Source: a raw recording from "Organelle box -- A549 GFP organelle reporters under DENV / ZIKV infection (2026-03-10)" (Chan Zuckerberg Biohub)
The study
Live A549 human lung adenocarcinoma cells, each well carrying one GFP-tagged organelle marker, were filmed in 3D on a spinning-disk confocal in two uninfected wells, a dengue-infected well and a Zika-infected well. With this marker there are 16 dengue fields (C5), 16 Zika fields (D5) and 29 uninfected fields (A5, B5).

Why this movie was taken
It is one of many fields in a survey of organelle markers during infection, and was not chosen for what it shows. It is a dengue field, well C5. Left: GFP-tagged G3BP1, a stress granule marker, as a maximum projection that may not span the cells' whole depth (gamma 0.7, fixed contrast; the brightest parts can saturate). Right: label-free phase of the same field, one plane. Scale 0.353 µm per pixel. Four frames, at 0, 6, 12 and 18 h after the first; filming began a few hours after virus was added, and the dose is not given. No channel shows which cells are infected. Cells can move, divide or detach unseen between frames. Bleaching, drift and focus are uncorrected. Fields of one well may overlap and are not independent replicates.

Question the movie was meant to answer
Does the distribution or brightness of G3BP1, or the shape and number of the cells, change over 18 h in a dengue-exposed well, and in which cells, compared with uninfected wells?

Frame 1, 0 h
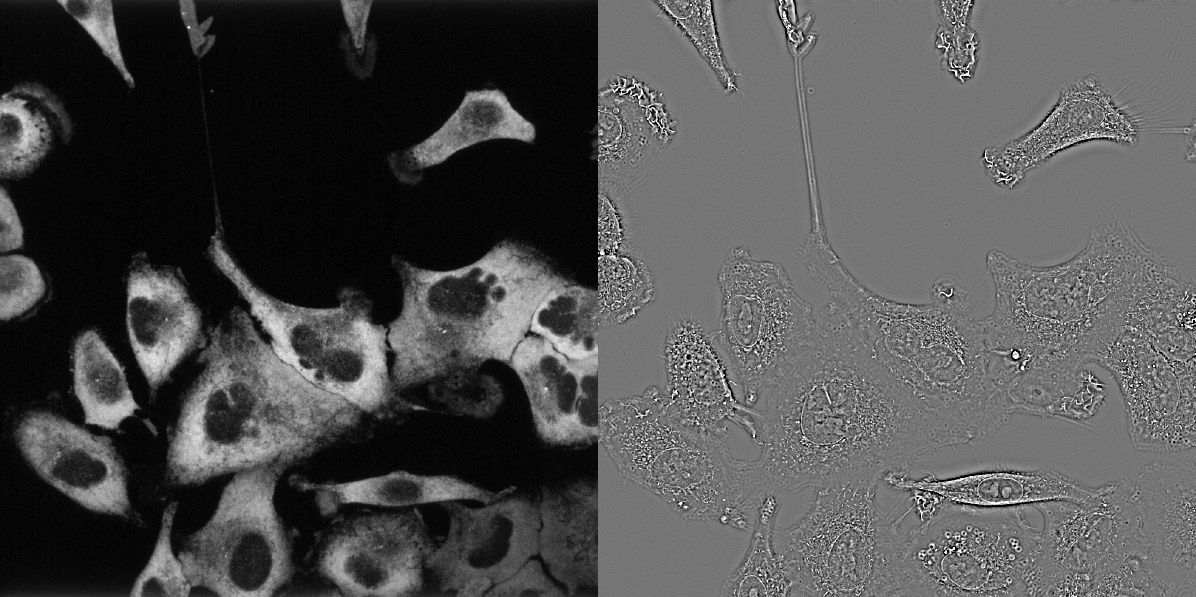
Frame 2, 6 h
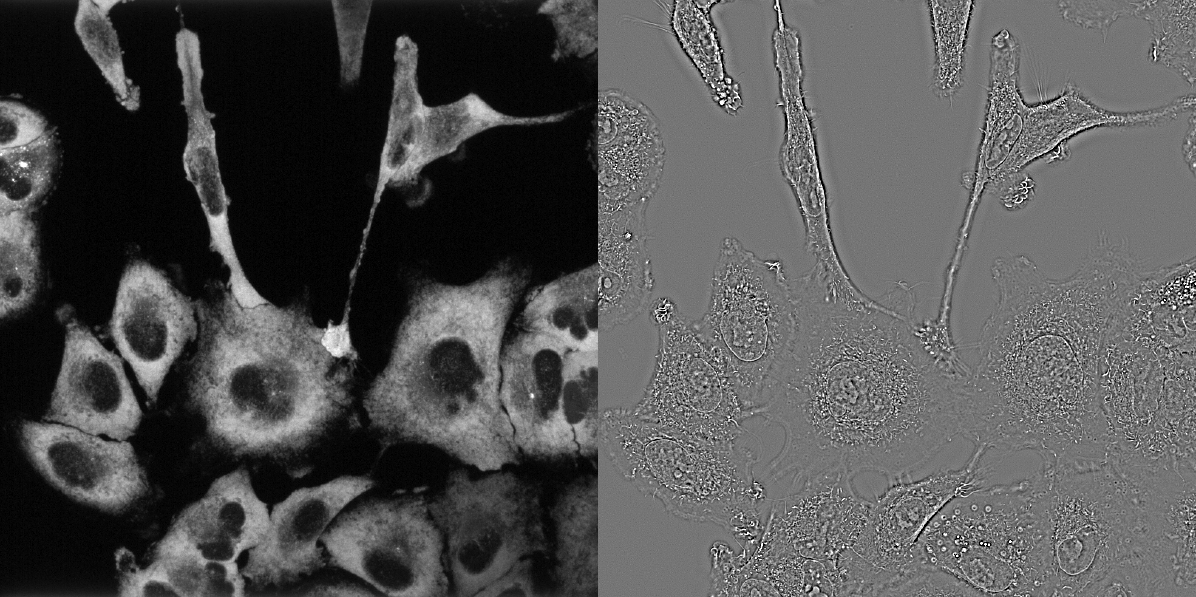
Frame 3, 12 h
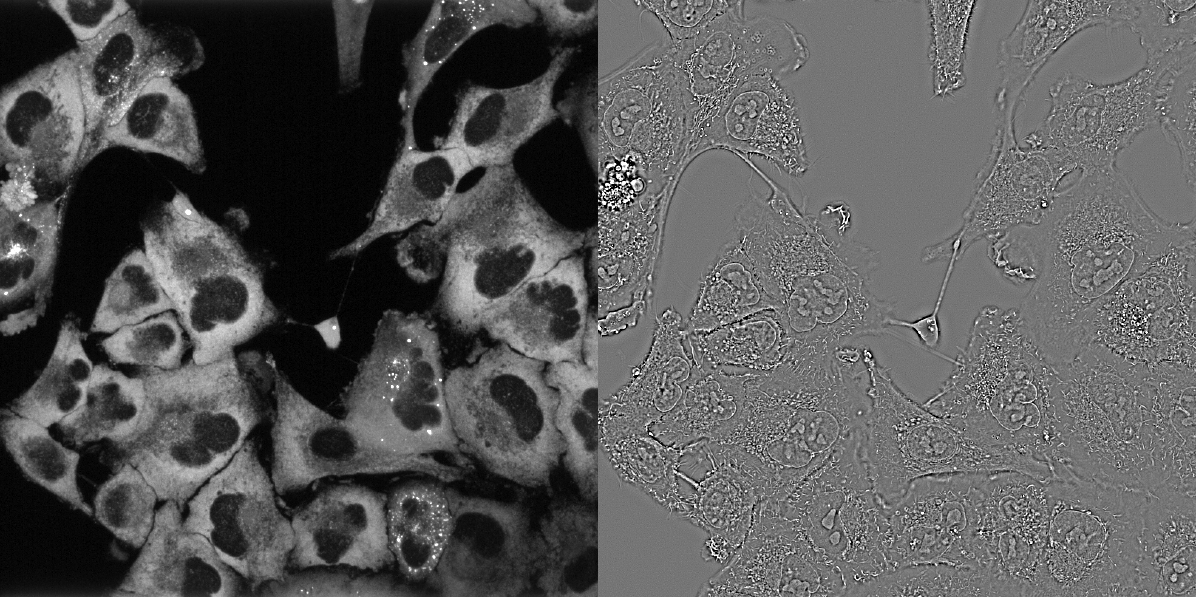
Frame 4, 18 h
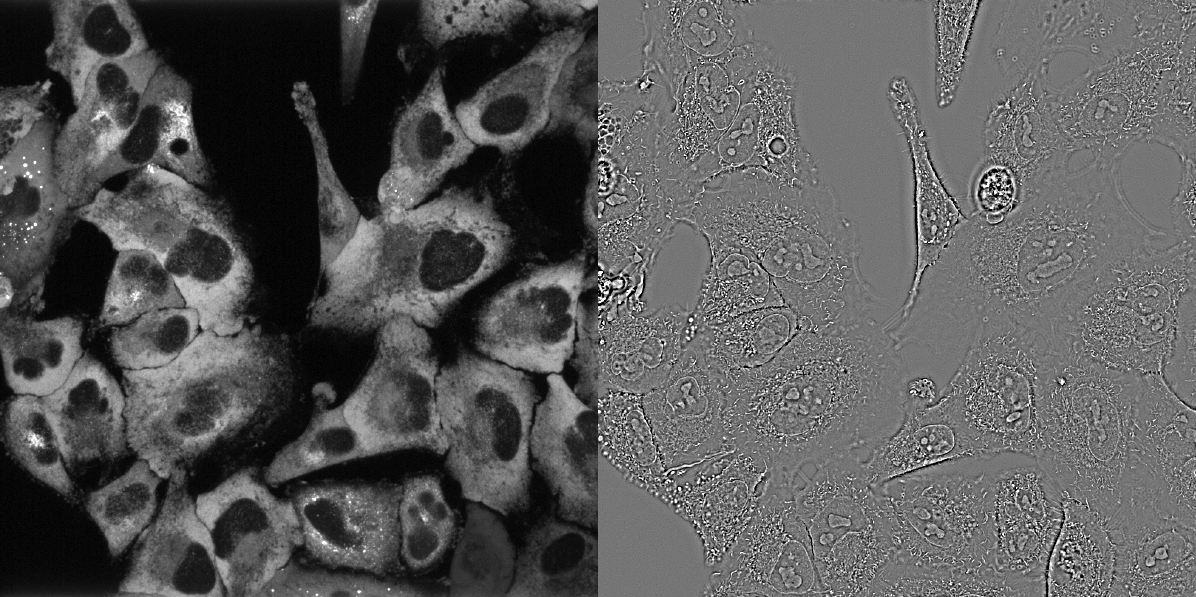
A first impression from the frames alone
Neighbouring cells seem to exchange G3BP1 states: one loses foci while the other gains them. At 12 h the compact cell is packed with foci and its left neighbour is diffuse. At 18 h cells of similar shape at nearly the same sites show the reverse: the neighbour is speckled throughout and the compact cell holds only a few foci. The earlier notes left open dissolution and reformation or cells changing places; here the small displacement makes persistence of both cells more plausible than elsewhere. In other work, infected cells can form and dissolve stress granules asynchronously through PKR and eIF2α phosphatase activity, so out-of-phase neighbours would be expected if that happens here. Spread of virus or of a stress signal between neighbours is a further guess.

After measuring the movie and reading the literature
One cell loses G3BP1 clumps, its neighbour gains
In a dengue-exposed well, the clumps of a stress-granule protein largely disappeared from the site of one cell and appeared at the site of its neighbour within six hours; most likely each cell changed on its own, but four widely spaced frames cannot prove that they are the same two cells.

What cannot be tested comes first: four frames 6 h apart give no continuous track, no channel shows infection, only one granule marker is present, and the image is a maximum projection that may miss part of the cell. Identity, cause and mechanism are therefore inferred.

G3BP1 is diffuse in unstressed cells and gathers into granules when translation stalls. At the lower edge of this dengue field, a compact cell full of foci at 12 h lies beside a larger diffuse cell; at 18 h the pattern is reversed. In this 1 pair, the left site goes from 3 to 32 foci and the compact site from 36 to 6, the same direction at four thresholds and four outline sizes. Drift and sharpness are unchanged, and opposite changes in touching cells exclude global focus or bleaching.

Did both cells persist? Size and total GFP fit persistence better than a swap (summed log change 0.48 against 1.32), but total GFP largely follows area, so these are nearly one test. Median GFP is neutral, and the left nucleus changes from two-lobed to elongated, which speaks against it. I give persistence about 75%. The compact cell also shrank by 25%, with hazier nuclei and a central patch left, so depth or clustering may account for some of its loss. Projection cannot easily create the left cell's new foci.

Elsewhere, a dim Zika-field cell recognisable in phase largely loses its foci while its neighbour gains them, and a dengue cell of uncertain identity goes from 25 to 0. Against frequent clearing, 7 of 11 foci-bearing cells followed by eye kept foci for 6 h, 3 cleared and 1 redistributed; the sample was not exhaustive. Neither of two uninfected fields showed a cell filled with scattered foci, but two fields cannot establish that infection causes them, and this field's own total count fell from 12 to 18 h.

The best reading is independent change of state. Other cells also gained foci in that interval, so coupling is not needed, though the chance rate was not computed. "Exchange" and spread are unsupported, and one transition per cell shows no oscillation.

The record has no paper and reports no result. The nearest paper opened, PMC5225315, cites few sporadically oscillating granules in dengue-infected Huh7 cells but saw none itself; a review describes such cycles for hepatitis C virus; the original was not open. What is left is a possible A549 example of a known behaviour, worth little until filmed every 5-10 min with a nuclear marker.

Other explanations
1. Swapped or replaced cells: about 20-25%. For: 6 h gap, motile cells, left nucleus looks different, 7 of 11 foci-bearing cells kept foci, and a swap would let both states persist. Against: a swap needs GFP changes of -55% and +67% and area changes of -49% and +63%.
2. Compact cell's foci left the projected depth, or merged centrally: about 15% as main cause of the loss. For: smaller area, hazier nuclei (5th percentile 9.9 to 15.8), central patch. Against: foci had filled the cytoplasm; cell and nuclear outlines remain visible. It does not explain the left cell's 32 foci.
3. Foci are another G3BP1 body (RNase L-dependent bodies, bystander paracrine granules): about 25%, overlapping with the main reading. Foci in the exposed wells differ in form between cells; no second marker.
4. Virus or stress signal passed from compact to left cell: about 5%, untestable here.
5. Compact cell deteriorating: about 10%; it shrank but stays attached with visible nuclei.
6. Global focus, bleaching, drift or display scaling: excluded by opposite changes in touching cells under one fixed contrast.

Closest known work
Nearest opened: PMC5225315, Roth et al. 2017, dengue/Zika. It cites the group's earlier finding that dengue-infected Huh7 cells show few sporadically oscillating stress granules, yet detected none with eIF3B in its own Huh7 experiments and found that dengue attenuates arsenite-induced granules. Same: transient granules under dengue. Differs: cell line and marker. Left as new: at most one A549 pair with live G3BP1 changing in opposite directions.
PMC7552005 (opened), review: hepatitis C virus gives stochastic granule assembly/disassembly cycles controlled by PKR and GADD34, also with Newcastle disease and Sendai viruses. Same: on/off states. Differs: viruses; repeated cycles seen.
PMC8976915 (opened): feline calicivirus infection induces fast-dissolving G3BP1 granules in bystander cells through a soluble signal. Same: quick loss, possible neighbour effect. Differs: virus, signal demonstrated.
PMC13497286 (opened): live imaging of SFV and MHV granules dissolving as infection proceeds. Differs: viruses, population counts.
PMC3873964 (Ruggieri 2012): tried, not in the open collection; known only through citing papers.
PMC7307175 (not opened; abstract): RNase L and PKR-mediated antiviral granules.

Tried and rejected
Whole-field spot counts at low thresholds did not separate infected from uninfected fields because cytoplasmic grain was counted. At threshold 40 DENV_1 rises 72 to 242, DENV_10 128 to 222 and ZIKV_11 120 to 264, while uninfected fields go 64 to 23 and 45 to 33; but this field falls from 161 to 124 between 12 and 18 h, infected fields DENV_10 and ZIKV_11 already started higher, and counts are not per cell. A relative threshold gave noisy counts in diffuse cells (left 23, precursors 35 and 41) and was replaced by a fixed one. Automated nuclear segmentation of the left cell merged haze with nucleus, so was not used. An upper pair in this field looks similar but its nuclear shape changed too much to count. Loss rates were not calculated. Four listed movies were not opened (limit of 5).

